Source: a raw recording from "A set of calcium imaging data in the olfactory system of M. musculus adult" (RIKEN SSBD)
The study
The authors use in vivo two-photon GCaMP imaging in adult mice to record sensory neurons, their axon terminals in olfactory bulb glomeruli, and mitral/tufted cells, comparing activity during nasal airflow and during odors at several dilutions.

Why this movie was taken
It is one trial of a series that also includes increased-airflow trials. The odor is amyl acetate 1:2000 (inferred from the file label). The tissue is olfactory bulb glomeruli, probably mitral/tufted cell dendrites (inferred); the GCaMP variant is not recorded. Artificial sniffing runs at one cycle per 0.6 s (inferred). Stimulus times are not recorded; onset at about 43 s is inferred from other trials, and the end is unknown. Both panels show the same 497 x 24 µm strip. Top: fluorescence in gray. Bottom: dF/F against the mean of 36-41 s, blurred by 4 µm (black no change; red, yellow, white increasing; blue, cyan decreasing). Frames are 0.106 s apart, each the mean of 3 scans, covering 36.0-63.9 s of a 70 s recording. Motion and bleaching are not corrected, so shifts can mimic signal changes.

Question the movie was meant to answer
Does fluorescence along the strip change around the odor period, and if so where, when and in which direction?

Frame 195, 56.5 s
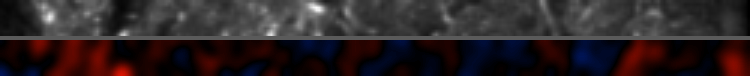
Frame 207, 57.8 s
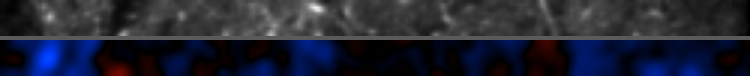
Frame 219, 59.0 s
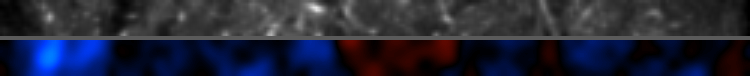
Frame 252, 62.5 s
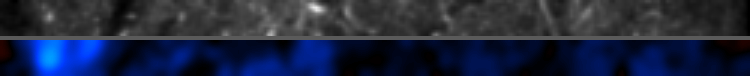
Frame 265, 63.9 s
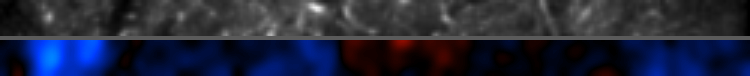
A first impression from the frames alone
After the odor the far glomerulus falls 20–30% below baseline and almost loses its airflow rhythm. Seen: GCaMP falls below baseline from about 57 s, levels off near -30% at the bright spot and about -20% toward the gap, and stays there to the end. The notes measured its sniff swing at 1–2%, against about 7% before the odor. The fibrous patch near the other end still swings by about 9%. The low ends at the dark gap. Uniform bleaching or loss of airflow would also affect the other glomeruli. Inference: this glomerulus has lost its mechanosensory (airflow) drive after odor, through adapted receptor axons, presynaptic inhibition or persistent local inhibition. The companion airflow trial, as recorded in the notes, gives a shallower low with most of the rhythm kept. That suggests odor and airflow draw on a shared receptor pathway that odor can exhaust.

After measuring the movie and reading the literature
After odor, one glomerulus loses its airflow rhythm
In one trial, after an odor response lasting about 12 seconds, one small processing unit of a mouse's smell center became dimmer than before and nearly stopped pulsing with the nasal air rhythm until the clip ended, while other parts of the same strip kept pulsing; the cause is untested.

The tests that would settle this could not be run: there is no blank, no repeat of the odor trial, no sensory-axon recording and no reference channel. What follows is one glomerulus in one odor trial, with one airflow trial for comparison.

Glomeruli in this strip pulse with each artificial sniff without added odor. Before the stimulus the far glomerulus pulses by about 10.5% at 1.66 Hz. It responds strongly from about 44 s, crosses baseline near 57 s, and from 60 to 63.9 s lies flat, about 45% below baseline at its bright spot and 30% elsewhere. Its pulsing falls to 1.5-2.6%, against an off-frequency level of 0.4-0.9%; windows of equal length agree. The observation is confirmed, with a deeper low than first written.

It is local. In the same frames the fibrous patch keeps 105% of its rhythm and the near glomerulus 108%, so airflow continued. Regions beyond the gap show a milder version. In the airflow trial the far glomerulus falls 15-23% and keeps 48-68% of its rhythm, and the near glomerulus falls 29% and keeps 58%. The near glomerulus, despite the largest odor response (+232%), ended only 7% low after odor. The after-effect therefore did not follow response size here, which speaks against odor simply exhausting a pathway shared with airflow.

Best reading (inference): reduced ongoing sniff-driven excitation, by adaptation or inhibition. Low and rhythm loss coincide along the strip (rho 0.73 and 0.75, circular-shift p 0.008 and 0.016). Whether it arises in axons or in the bulb is untested, as is whether the baseline rhythm is mechanical.

Measurements against a simple story: the rhythm falls together with the mean, and at near-baseline brightness it was down only by about 30%, so indicator compression may exaggerate the loss. Brighter pixels fell more than dim ones (0.58 against 0.79 of their former level); background light or a small axial shift could do that. The slow-indicator ratio varies widely between regions.

Could processing create it? Frames average three scans, and the strip is a single plane with no motion correction. Averaging acts equally before and after, so it cannot remove a rhythm from one place only. Lateral shifts are under 0.1 um. A change of focus remains possible. The clip ends at 63.9 s, so recovery is unknown.

The source paper, probably Iwata et al. 2017 (inferred), was not readable. The nearest opened paper, PMC4585128, shows habituation of odor responses after long exposure; PMC8474650 shows output adaptation. The loss of airflow rhythm is the part I did not find in print, after limited searches. Repeats, dilutions and blanks of this strip, out to 70 s, are the next step.

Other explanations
1. Odor exhausts the receptor pathway that also senses airflow (first reader). About 15%, inside the sensory-side share. For: the far glomerulus is driven by odor and by airflow and is low after both. Against: the near glomerulus, driven by both, kept its rhythm after odor.
2. Persistent local or presynaptic inhibition. About 30%, the bulb-circuit share. For: local, gradual. Neutral: one small bright structure at the gap returned to baseline by about 60 s while the low stayed; inhibitory cells not imaged.
3. Indicator compression: calcium falls for any reason and GCaMP's nonlinearity hides the remaining pulses. About 10% as the main cause of the rhythm loss, and possibly a contributor to the best explanation. For: rhythm falls with the mean. Against: at a similar low (-29%) the near glomerulus in the airflow trial kept 58% of its rhythm, against 15% here; different glomeruli may sit at different points of the curve.
4. The baseline rhythm is a response to trace odor, not mechanical. About 10%. Not testable without a blank.
5. Axial shift, motion or bleaching. About 8%. For: brighter pixels fell most. Against: lateral shifts tiny, pattern kept (0.97), other regions stable, rhythm lost more than brightness.
6. Spontaneous or trial-specific change. About 10%: one trial, though it starts as the response ends.
7. Airflow altered after the stimulus. About 2%: the fibrous patch keeps 105% of its rhythm.

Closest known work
Nearest opened: PMC4585128 (passages). Thirty seconds of odor reduces later glomerular odor responses for minutes and also those to a similar odor; its title attributes this to reduced peripheral input. Same: after-effect in GCaMP mouse glomeruli. Differs: tested with odor pulses; the passages read do not report the airflow rhythm or a sub-baseline plateau. What is left as new: the near-complete loss of the airflow rhythm in one glomerulus, in one trial.
PMC8474650 (passages): bulb output adapts more than input; 438/500 output glomeruli return to baseline after odor and 62/500 have complex dynamics, 2 of them an off increase followed by suppression. Differs: no loss of sniff rhythm in passages read.
PMC5719977 (passages): mitral cells adapt to continuous odor; measured during odor.
PMC7378796 (passages): sniff-locking without odor in sensory and output neurons; no odor after-effect in passages read.
PMC6597857 (passages): artificial inhalation; clean-air responses between odor periods; suppression visible only when ongoing activity is high.
PMC7335155 and PMC4219419 (passages): no direct match.
PMC4299258 (odorant receptors and mechanosensitivity): not readable, known only by citation.

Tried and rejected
- Lateral motion and general bleaching: rejected. Axial shift: not rejected; the brightness-quartile test went against pure scaling.
- Unequal window lengths: length-matched windows give the same result.
- Sensitivity control: the same fit finds the fibrous patch's 14% rhythm in the same frames.
- Chance spatial match: circular-shift null, p = 0.008 and 0.016.
- Response size as the cause: rejected by the near glomerulus.
- The small bright gap structure as a sustained driver: it returned to baseline while the low stayed.
- Exponential fits to airflow-trial decays failed and are not used. One script failed on formatting, rerun.
- Searches for sub-baseline after-effects and odor-airflow cross-adaptation found no match.

